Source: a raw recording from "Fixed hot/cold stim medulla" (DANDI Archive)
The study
The authors use two-photon calcium imaging in live larval zebrafish while the water flowing past them is warmed and cooled, to ask how neurons of the medulla represent hot and cold stimuli.

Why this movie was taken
It is one of many recordings. Optical planes through the hindbrain were imaged one after another, each during its own run of the temperature sequence. This is plane index 1 of fish 88, 6 days post fertilisation, nac -/-; Elavl3-H2B:GCaMP6s. It is aimed at the medulla, but the field can include neighbouring regions. The single grey panel shows H2B:GCaMP6s in neuronal nuclei: each small spot is a nucleus, brighter when its neuron is active. There are 171 frames, each a 6.3 s average, over 0-1068 s; pixels are 0.893 µm. Approximate temperatures: 24.7 °C at start, 18.6 at 77 s, 25.1 at 102 s, 30.7 at 161 s, 33.8 near 215-223 s, 18.2 during 412-496 s, 25.2 during 540-626 s, 32 during 659-734 s, 18.1 during 921-970 s, 29.2 during 1006-1022 s, 25.3 at 1050 s, 30.1 at the end. Averaging hides fast events; motion and bleaching are uncorrected, the focal plane can drift, and orientation may be rotated or mirrored.

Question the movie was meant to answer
Does the fluorescence of any nuclei in this plane change with water temperature, and if so, where and when?

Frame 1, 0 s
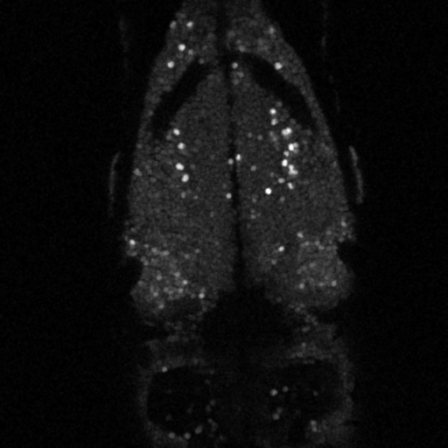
This plane crosses the living brain of a 6-day larva, probably mostly hindbrain, with mirror-image halves meeting at a cell-poor midline. The tapering end is probably caudal, where the medulla approaches the spinal cord, and the broad end rostral. There, the sparse nuclei in dark hollows probably lie within neuropil, which a nuclear indicator leaves dark.

In other larval zebrafish work, trigeminal sensory neurons carry temperature information from the skin of the head into the hindbrain, where circuits turn heating and cooling into swimming and turning commands. Spikes let calcium into neurons, and some reaches the nucleus, where H2B:GCaMP6s brightens and decays over seconds. The water ramps will test whether neurons track warmth, cold or the direction of change.

At about 24.7 °C, most neurons are dim and tightly packed, consistent with low activity. A minority stand out: lateral groups on both sides of the main cell mass, more numerous on one side, a few beside the midline, and clusters in the rostral lateral regions. They may be tonically active, responding to scan onset, or simply rich in indicator; one frame cannot separate these. The left-right imbalance could reflect a tilted plane. No temperature response can be claimed yet; this is the reference state.

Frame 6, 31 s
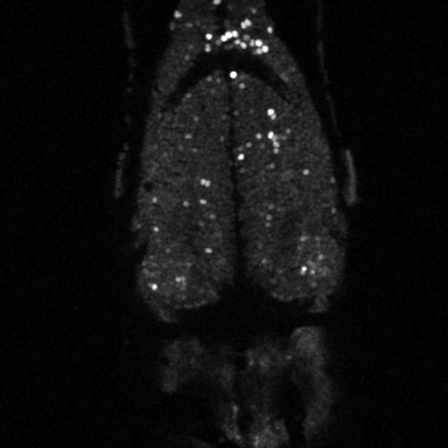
The brain first settles into a different focal plane, and only then does genuine activity become separable. Through about 19 s the neuropil bands join into an arch across the midline, the rostral hollows vanish and most of the lateral active groups are lost, so the wholesale replacement of nuclei mainly reflects new cells entering view. This corrects the earlier note: 0 s is not a usable reference for this plane; about 25 s is better.

Between 25 and 31 s the anatomy barely moves, yet an adjacent pair and several other neurons brighten in a loose longitudinal row beside the midline, on one side only. That probably reports a burst of spiking within one or two averages. One-sided activity could reflect a turn or eye movement, but behaviour is not shown. The caudal cluster beyond the arch and the nucleus at the midline tip stay bright, suggesting sustained activity or high indicator content. No temperature link is established yet.

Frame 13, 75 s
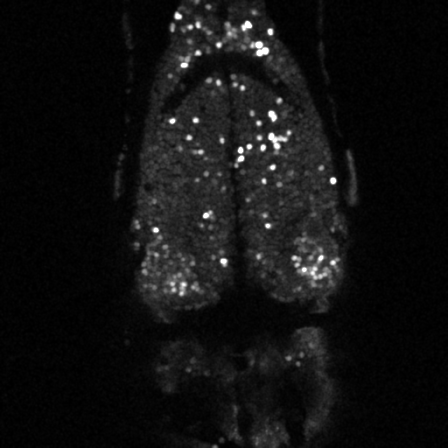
As the water approaches its first cold point, about 18.6 °C at 77 s, more neurons are recruited than fall silent. From about 44-50 s, neurons light up near the midline on both sides, and the paired rostral-lateral clusters fill in: one strengthens by 50 s, the other mainly by 63-75 s. The row that fired at 31 s is already quiet by about 50 s at unchanged depth, so it did report a short burst. On the opposite side, a medial group that was bright by 25 s, the one-sided group, gains signal and new neighbours, more like sustained or repeated spiking.

Other neurons do the opposite. The nucleus at the midline tip dims after 50 s and is largely lost by 75 s, as are several in the middle of the caudal cluster, while more lateral caudal neurons brighten. With the brain outline and many bright nuclei staying in place, mixed gains and losses argue against bleaching or a uniform gain change, though slow focal drift could swap some cells. The risers are cold-active candidates and the faders are cold-suppressed candidates. Spontaneous or swimming-related activity remains possible; rewarming will test this.

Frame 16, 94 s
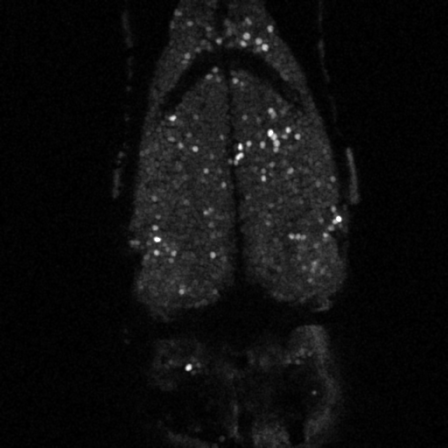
As the water rewarms from about 18.6 °C toward 25 °C, much of the cold-recruited population goes quiet. Both rostral-lateral clusters stay bright at 82 s; one weakens by 88 s, and both then lose about 70% of their bright signal within a single average, by 94 s near 23 °C. Many caudal neurons beyond the arch dim as well. This is what cold-active neurons should do once cold drive stops and nuclear calcium clears over seconds.

The tissue also changes depth. The neuropil arch thickens, and a bright nucleus beside the rostral midline fades as its neighbour appears. At 88 s, chains of nuclei emerge at the lateral margins on both sides, followed by a short row beside one fading cluster. These could be warming-recruited neurons, but new cells entering focus are at least as likely. The clusters' loss fits drift less well: by 94 s the brain is passing back through depths at which both clusters were full at 75-82 s, so their cold-active label survives this test.

The one-sided medial group keeps its arrangement but loses about half its strength by 94 s, so it too is a cold-active candidate.

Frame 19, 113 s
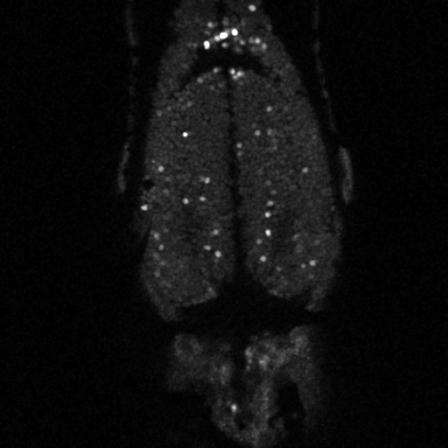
As the water returns to about 25 °C near 102 s, a largely different set of neurons becomes bright, but much of this turnover is probably the plane moving to another depth. The neuropil arch contracts toward the midline, an unlabelled hole, perhaps a vessel, opens at one lateral margin by 101 s, and the rostral tissue is reshaped.

Bright neurons now form loose longitudinal rows on both sides. On the side of the hole, the neurons that burst together at 31 s fire again: they are bright at 101-107 s and fading by 113 s. Their return as a set, first in slowly cooling and now in rewarmed water, suggests a shared input with its own timing, perhaps motor, rather than a simple temperature code. On the other side, row members appear in steps at fixed positions through 113 s. Elsewhere, hindbrain neurons lie in columns ordered by structure and function [PMC4978520], so row neighbours could share a role, or simply lie at this depth.

Caudal neurons beyond the arch brighten, though depth changes as they do, while the one-sided medial group keeps fading. The lateral chain and short row also vanish, weakening my suggestion that they were warming-recruited.

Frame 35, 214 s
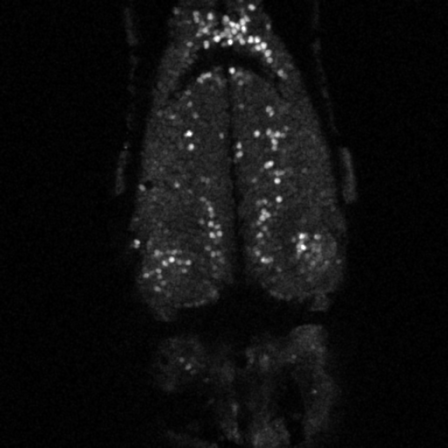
As the water warms from about 25 °C toward 34 °C, neurons in the caudal cluster beyond the arch are recruited in step with the ramps, making them the strongest warmth candidates so far. Through 144 s they form little more than a short bright row; near 30.7 °C at 163 s many neighbours join, and by 170-182 s the group is dense. The brain moves between two depths, but anatomy matches closely between 144 and 163 s and between 132 and 182 s, so drift explains the rise poorly. The group then thins by 201 s, after the water dips to 28.6 °C, and strengthens again by 214 s near 33 °C.

Two brief episodes stand out. At 188 s, neurons light up across both lateral and medial hindbrain for about one average. At 207 s nuclei smear while both medial rows brighten: the fish probably struggled or swam, so motor drive must contribute to part of this activity.

At 214 s, both rostral-lateral clusters and longer medial rows appear, but the arch widens and rostral tissue changes, so new cells contribute. These clusters may respond to heat as well as cold, mix heat-active and cold-active cells, or simply lie at this depth.

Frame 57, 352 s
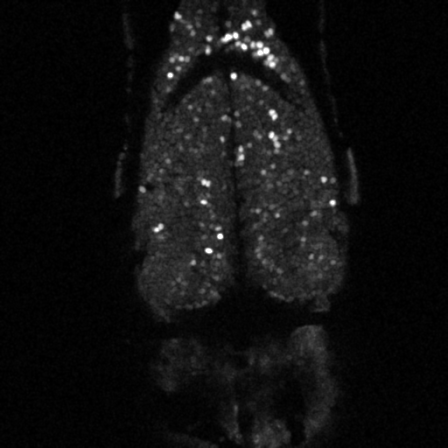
During the long hot plateau, while the water only drifts from about 34 to 31.8 °C by 319 s, both rostral-lateral clusters flare and then fall silent. They peak near 220 s; one is nearly empty by 258 s and the other almost gone by 314-327 s. Anatomy matches closely from 239 to 327 s, so drift explains the loss poorly. The fade outlasts indicator decay and happens in water that stays hot, so it probably reports adaptation, or a response to warming rather than to sustained heat.

The caudal neurons beyond the arch do not fade smoothly. They thin to less than half their 226 s strength by 264 s, surge again at 270-276 s, thin once more and surge again at 314-320 s. At 270 s nuclei smear and both medial rows brighten together, much as at 207 s, so a swim or struggle probably drives this surge. In hot water this group therefore seems to follow motor episodes or arousal as much as temperature.

Cooling begins only after 319 s. At 352 s, near 27 °C, the arch widens and many different nuclei appear, so the newly bright medial and lateral neurons cannot yet be called cold-recruited.

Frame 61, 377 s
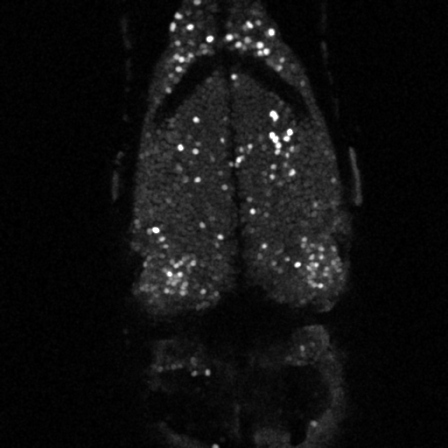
In the middle of the long cooling ramp, as the water passes from about 27 to 23.5 °C, both rostral-lateral clusters light up again, the left-right pair filling in sequence: one is already beginning at 358 s, the other follows at 364 s, and both are dense by 371-377 s. The one-sided medial group also gains signal step by step at fixed positions and adds neighbours, while the nucleus at the midline tip begins to fade and the central caudal neurons lose ground to more scattered ones. This repeats the pattern of the first cooling, which strengthens these groups as cooling- or cold-active candidates and the tip nucleus as cold-suppressed; the clusters cannot be called heat-only.

Drift remains a rival explanation. The neuropil arch widens and the rostral tissue hollows as the clusters fill, so the tissue may be returning to the same depth. The medial neurons opposite the group, which had fired again at 352 s, vanish by 358 s, either because another short burst ended or because they left focus, whereas the group's gradual gain at fixed positions more plausibly reflects sustained spiking. The cold plateau should show whether the activity persists.

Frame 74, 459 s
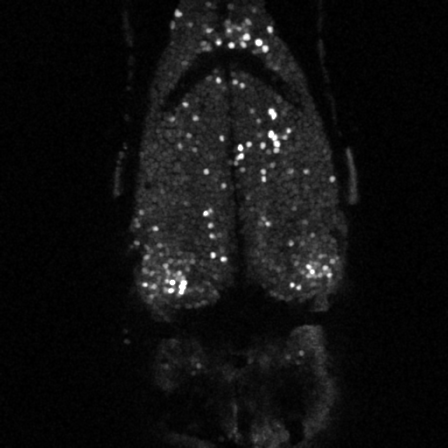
As cooling gives way to the roughly 18 °C hold, recruitment peaks and then thins, leaving a smaller set of persistently active neurons. Both rostral-lateral clusters about double in strength between 377 and 415 s, and the medial groups on both sides gain members. Anatomy stays closely matched from 377 to 427 s, so this rise must be mostly spiking and is the cleanest sign yet of cooling- or cold-driven activity. After 433 s, many neurons dim, including most of the group opposite the one-sided medial group and the outer members of both clusters. The core of the one-sided group stays bright throughout, making it another candidate for sustained cold activity. The faders could be responding to falling temperature or adapting.

Drift limits that reading of the fading: from 433 s the tissue rostral to the clusters changes and its short bright row disappears. A longitudinal medial row also emerges on the side opposite the one-sided group. A strong member near its rostral end switches on by 402 s; the others climb slowly and become distinct only by 446-459 s, through late recruitment, new cells entering focus, or both.

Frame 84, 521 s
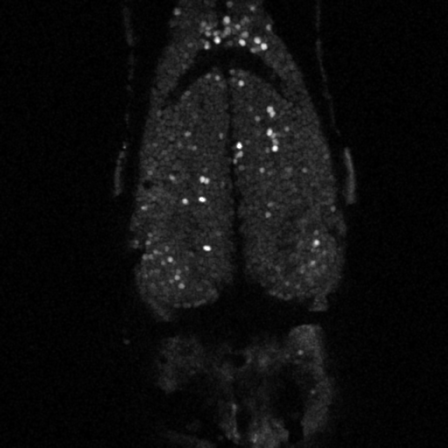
As the cold hold ends and the water rewarms from about 18 °C, both rostral-lateral clusters fall silent together, their clearest temperature-linked change so far. They flicker but stay dense through 509 s, then lose most bright members by 521 s, near 22 °C, while the arch, midline and vessel-like hole closely match. Drift therefore explains this loss poorly. A fall in cold-driven spiking followed by nuclear calcium clearance is likely, with warming actively inhibiting them another possibility. They dimmed during the hold but persisted to its end, so adaptation can only have been partial.

In the late medial row opposite the one-sided group, some members fade through the hold and the rest after about 496 s; all are quiet by 528 s. More caudally on that side, the set that burst at 31 s and again near 101 and 352 s fires once more, in sequence: a pair by 503 s, neighbours from 509 s, and a more rostral member by 521 s. Because the same neurons fired in cooling water at 31 and 352 s, they are poor warming-onset candidates; turning or eye movement is a guess. The one-sided group dims only partly, so its activity seems less tightly tied to cold.

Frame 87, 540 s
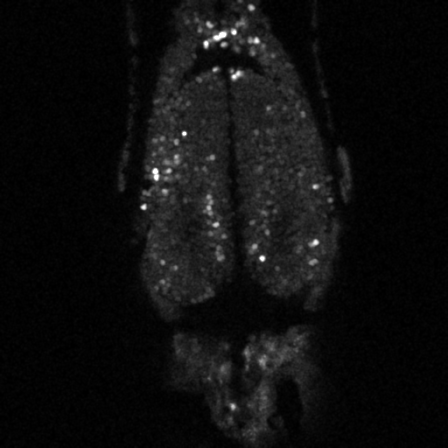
As the water returns to about 25 °C, a nucleus at the midline tip and neurons in the centre of the caudal cluster switch on. They brighten by 528 s, as the water passes 22-23 °C, while the arch and vessel-like hole still largely match 521 s. The tip nucleus was dark through the end of the cold hold at nearly the depth where it shone at 25-50 s, so drift explains this poorly and the cold-suppressed reading is strengthened: rewarming probably releases or excites it.

Within that same fairly stable anatomy, a lateral patch on the side of the one-sided group lights up at 528 s and is largely gone by 534 s, when neurons beside the hole on the opposite side appear, strengthening to 540 s. Alternating turn-related activity is a guess; the tissue is also moving. By 540 s the arch has narrowed and the rostral tissue is reshaped, so the new longitudinal medial rows, other nuclei now appearing at the tip, and the near-loss of the one-sided group cannot be assigned to temperature.

The row that fired in sequence from 503 s is already fading at 528 s, before the clear depth change, so its response was brief.

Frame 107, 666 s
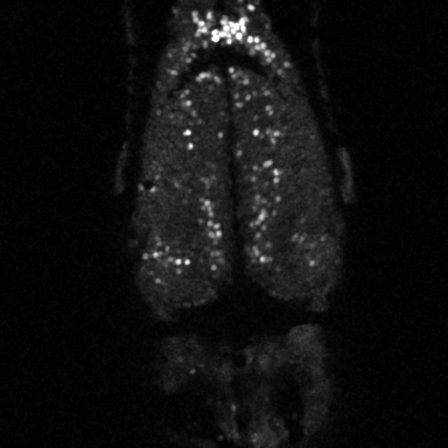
Heating toward 32 °C recruits neurons across the hindbrain, after a mostly quiet hold near 25 °C. The caudal group beyond the arch doubles its signal between 647 and 653 s, as the water passes 31 °C, and is a dense, bright band by 660-666 s; both medial rows also fill from 653 s. Anatomy barely changes over the first step, so increased spiking is likely. This repeats the first heating and strengthens the caudal group as warmth-active, although swimming or arousal could also drive it. Rostral tissue then changes, so some nuclei newly visible by 666 s may reflect drift.

One rostral-lateral cluster also revives, its partner only weakly. Both were empty at 653 s and the depth shifts as they appear, so a response to heating is possible but not secure.

The 25 °C hold is not silent. At 591 s neurons brighten together on both lateral sides and in the medial rows for about one average, lingering laterally on one side, like the episode at 188 s; a motor event is a guess. A lateral patch bright at 622 s is gone by 647 s. The bright nuclei at the midline tip through 584 s belong to a shallower depth and fade as the plane shifts back, so their loss says little about temperature.

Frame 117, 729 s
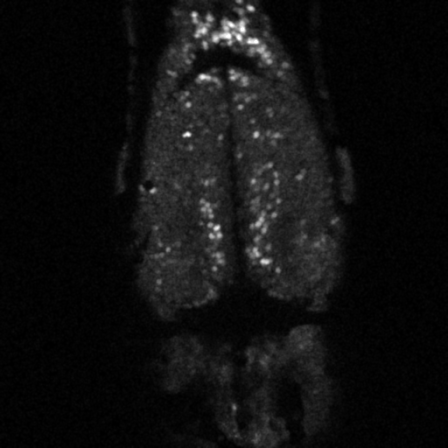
During the roughly 32 °C hold, several heat-recruited neurons lose activity although the water stays hot. The stronger rostral-lateral cluster, on the side of the vessel-like hole, peaks near 672 s and is sparse by 729 s, where the arch closely matches 666 s. Drift explains that poorly; adaptation, or a response to warming rather than sustained heat, is likely, as on the first hot plateau. The caudal group also thins from 672 to 704 s within fairly steady anatomy.

The medial rows dim to a few members by 678-704 s. One row brightens again at 716-722 s, and at 729 s both fill at nearly their 666 s positions while the caudal group more than doubles. Nuclei smear in that same average, as they did at 207 and 270 s, when the rows also surged. A swim or struggle is therefore the likeliest cause of this surge, although movement can also shift the plane. The rows are better read as motor-linked than as a measure of temperature.

Lateral neurons near the hole brighten at 710 s; at 716 s others do so on the opposite side, with part of that side's medial row. Turn-related spiking is plausible.

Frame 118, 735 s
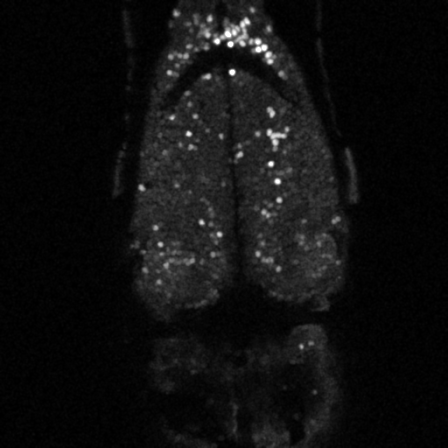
The brain shifts to another depth just as the hot hold ends near 734 s, so most of this turnover cannot be read as a response. The arch widens and lengthens laterally, the vessel-like hole nearly closes, the rostral hollows enlarge, and both medial rows break up into scattered nuclei. Smeared nuclei turn crisp and round within one average, fitting a movement, perhaps a swim, that displaced the tissue and then stopped.

What this depth shows is still informative. A branching set of bright neurons, probably the one-sided medial group, stands out opposite the hole while the water is still near 32 °C; only some have faint counterparts at 729 s. Cooling has barely begun, so that group is not active only in cold. The midline-tip nucleus that went dark in cold water is intensely bright here, as a cold-suppressed neuron should be at 32 °C. Caudal neurons beyond the arch remain bright, though partly different cells.

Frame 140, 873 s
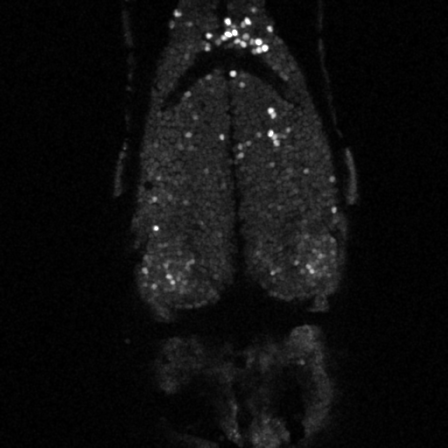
The hindbrain moves from its heat pattern toward the one seen during cooling, as the water falls from 32 to about 25.5 °C by 807 s and then drifts to about 24 °C. In the caudal group beyond the arch, the lateral rows are bright at 779 s and gone by 873 s, while central neurons dim to about 854 s and then recover. Both rostral-lateral clusters, sparse at 760-779 s, fill by 804 s; the one opposite the hole peaks near 810-817 s, its partner stays moderately bright to about 860 s. The water is still near 25 °C, so falling temperature rather than cold itself would be the drive. The vessel-like hole closes from 804 to 848 s, however, so depth probably adds cells then. At 779 and 873 s the arch and hole match well, so falling warm-driven spiking in the lateral caudal rows and modest renewed spiking in the clusters are likely.

The one-sided medial group stays bright throughout, suggesting tonic activity or high indicator content, whereas the row rostral to it fades by 779 s.

The bright midline-tip nucleus also persists. That is consistent with cold suppression, because the water has not yet fallen below about 23 °C.

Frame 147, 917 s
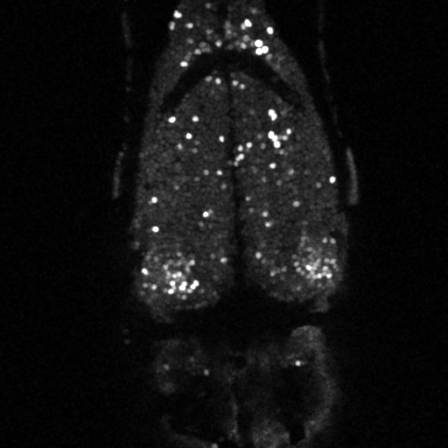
Late cooling toward the 18 °C plateau recruits neurons across the brain while others fall silent, and the arch and midline stay close to their 873 s form. The rostral-lateral cluster beside the vessel-like hole thickens first, from 880-886 s, and its partner follows mainly by 905-917 s. Medial neurons on both sides appear at fixed positions from about 892 s, most clearly by 905 s. This third recruitment on the way to cold, in fairly stable anatomy through 905 s, favours spiking driven by cooling or cold; the hole fades by 917 s, so a small depth change may add cells then.

The midline-tip nucleus dims by 892 s and is lost by 905 s, as the water passes from about 23 to 20 °C, while the caudal core thins and more lateral caudal neurons brighten. With anatomy closely matched, this strongly supports suppression of the tip neuron by cold. The one-sided group also gains strength and members, so tonic activity or indicator content alone does not explain it.

A patch beside the hole flares from 886 s, peaks near 898 s and largely subsides by 905 s, more like a brief, perhaps motor-related, episode than temperature coding.

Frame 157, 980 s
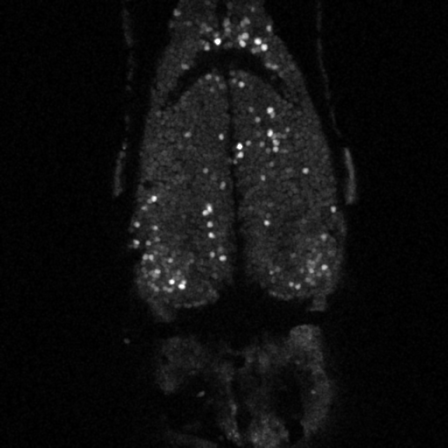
The 18 °C hold recruits a late set of neurons while others fade, much as in the previous cold hold. In the medial row opposite the one-sided group, the most caudal member has been on since about 905 s. A strong member near the rostral end switches on by 930 s, the neurons between them climb slowly at fixed positions through 949 s, the row peaks around 961-967 s, and it dims by 980 s as rewarming begins. As before, the rostral member switches on abruptly ahead of slowly climbing neighbours, although the most caudal one joined late last time, so the order is only partly repeated. This favours slow cold-driven recruitment, and most of the row appears while the arch still matches 930 s, so new cells entering focus are a weaker alternative than I allowed earlier.

The scattered medial neurons nearer the arch on that side weaken by 949 s, consistent with adaptation. Between 949 and 961 s the tissue shifts: the arch narrows and the vessel-like hole reopens. The reshuffling of central and lateral caudal neurons, and part of the clusters' loss, may therefore be focal. The cluster opposite the hole was already dimming at 949 s. The one-sided group survives the shift but loses brightness by 980 s, so reduced cold drive is plausible there.

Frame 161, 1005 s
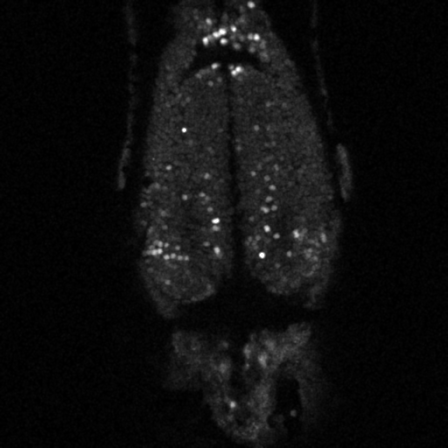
Rapid rewarming from 18 °C toward 29 °C quiets the cold-associated neurons and switches on others. Both rostral-lateral clusters dim by 986 s and are sparse by 993 s while the arch and vessel-like hole still match 980 s, repeating their silencing at the previous rewarming and favouring lost cold drive. The late medial row beside them disappears as quickly, whereas the one-sided group fades stepwise through 999 s, a better match to cold than I recently allowed.

The midline-tip nucleus, dark through the cold hold, lights up at 993 s near 24 °C in that same anatomy, and central caudal neurons intensify by 999 s, so release from cold or excitation by warming is likely. A few neurons between the hole and midline also brighten at 993-999 s; they belong to the set that fired at 101 and 503-528 s, but also at 31 and 352 s in cooling water, so they are not specific to warming.

By 1005 s the arch contracts and the rostral tissue is reshaped, so the medial rows and the now-prominent short lateral row partly reflect depth. Such shifts recur with temperature ramps, so repetition alone, which I leaned on earlier, cannot exclude drift.

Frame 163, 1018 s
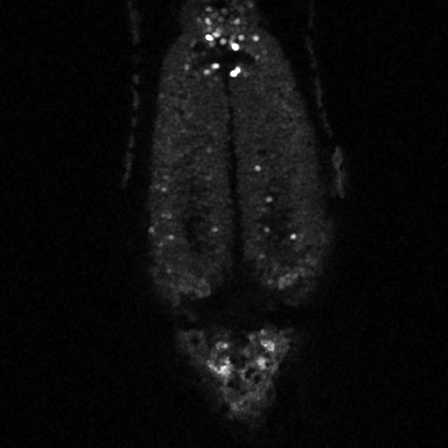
As the water holds near 29 °C, most turnover reflects the brain sinking or rising through the plane, including the brightest change at the midline tip. A pair of nuclei there intensifies by 1011 s and at least one stays bright at 1018 s, but this pair also shone at 113-182 s in water of about 24-29 °C and at 540-584 s near 25 °C, whenever the arch was this narrow. It therefore marks a depth at which active neurons lie, not a clear response to 29 °C, although sustained spiking in warm water is compatible. Caudal neurons beyond the arch also stay strong, but partly different, rounder nuclei come into view.

The short lateral row fades by 1011 s and is gone by 1018 s, and both medial rows shrink to scattered cells. Over the same steps the arch shortens, hollows open in the rostral halves and the tissue beyond the gap contracts. Loss of focus probably dominates, so falling activity cannot be inferred. The ragged patches brightening in that rostral tissue are probably new material entering focus too, since they do not resolve into individual nuclei.

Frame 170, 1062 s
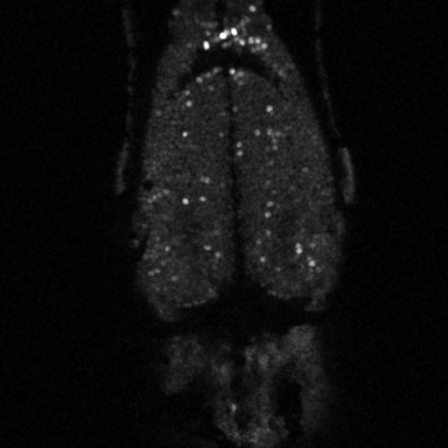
As the water cools from about 29 °C to 25 °C and then rewarms toward 30 °C, a few neurons change before the brain shifts depth. Between 1018 and 1030 s the arch and rostral patches match, yet scattered medial neurons opposite the vessel-like hole fade one by one, one gone by 1024 s and a brighter one weak by 1030 s, so falling spike rates are likely. Lateral neurons on the hole side brighten at 1043 s, when smearing suggests movement; swimming-related firing is a guess.

The midline-tip pair stays bright through 1049 s, near 25 °C, and dims only as the arch widens. Its brightness again follows depth rather than temperature.

The rostral-lateral cluster opposite the hole starts to fill at 1049 s and peaks at 1055 s. Cooling may recruit it, but the hole reopens and the rostral patches disperse, so new cells entering focus probably explain much of it, and most new nuclei by 1062 s.

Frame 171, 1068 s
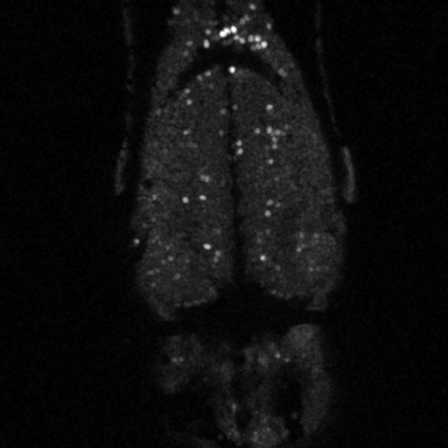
As the water rewarms toward 30 °C, the rostral-lateral cluster opposite the vessel-like hole loses its brightest members within one average. The hole, midline and many medial nuclei stay matched, so falling spiking is plausible, echoing this cluster's silencing at earlier rewarmings. The midline-tip nucleus intensifies at its position, as it should in warm water if cold suppresses it. However, its immediate neighbours fade and new nuclei appear in the rostral tissue, so a small depth change remains a rival for both.

The one-sided medial group also gains signal at fixed positions, and a neighbour rostral to its branch strengthens. Gaining during warming shows again that it is not active only in cold.

Across the run, temperature-linked activity is best supported in the rostral-lateral clusters, which fill during cooling and also, transiently, during some heating, then quiet on rewarming. The midline-tip nucleus is the best single cold-suppressed candidate, dark below about 20 °C and bright above about 23 °C. Caudal neurons favour heat but also surge when nuclei smear, so movement is mixed in. The brain's depth itself shifts with the temperature ramps, and swimming is unseen, so most individual neurons cannot be assigned firmly.

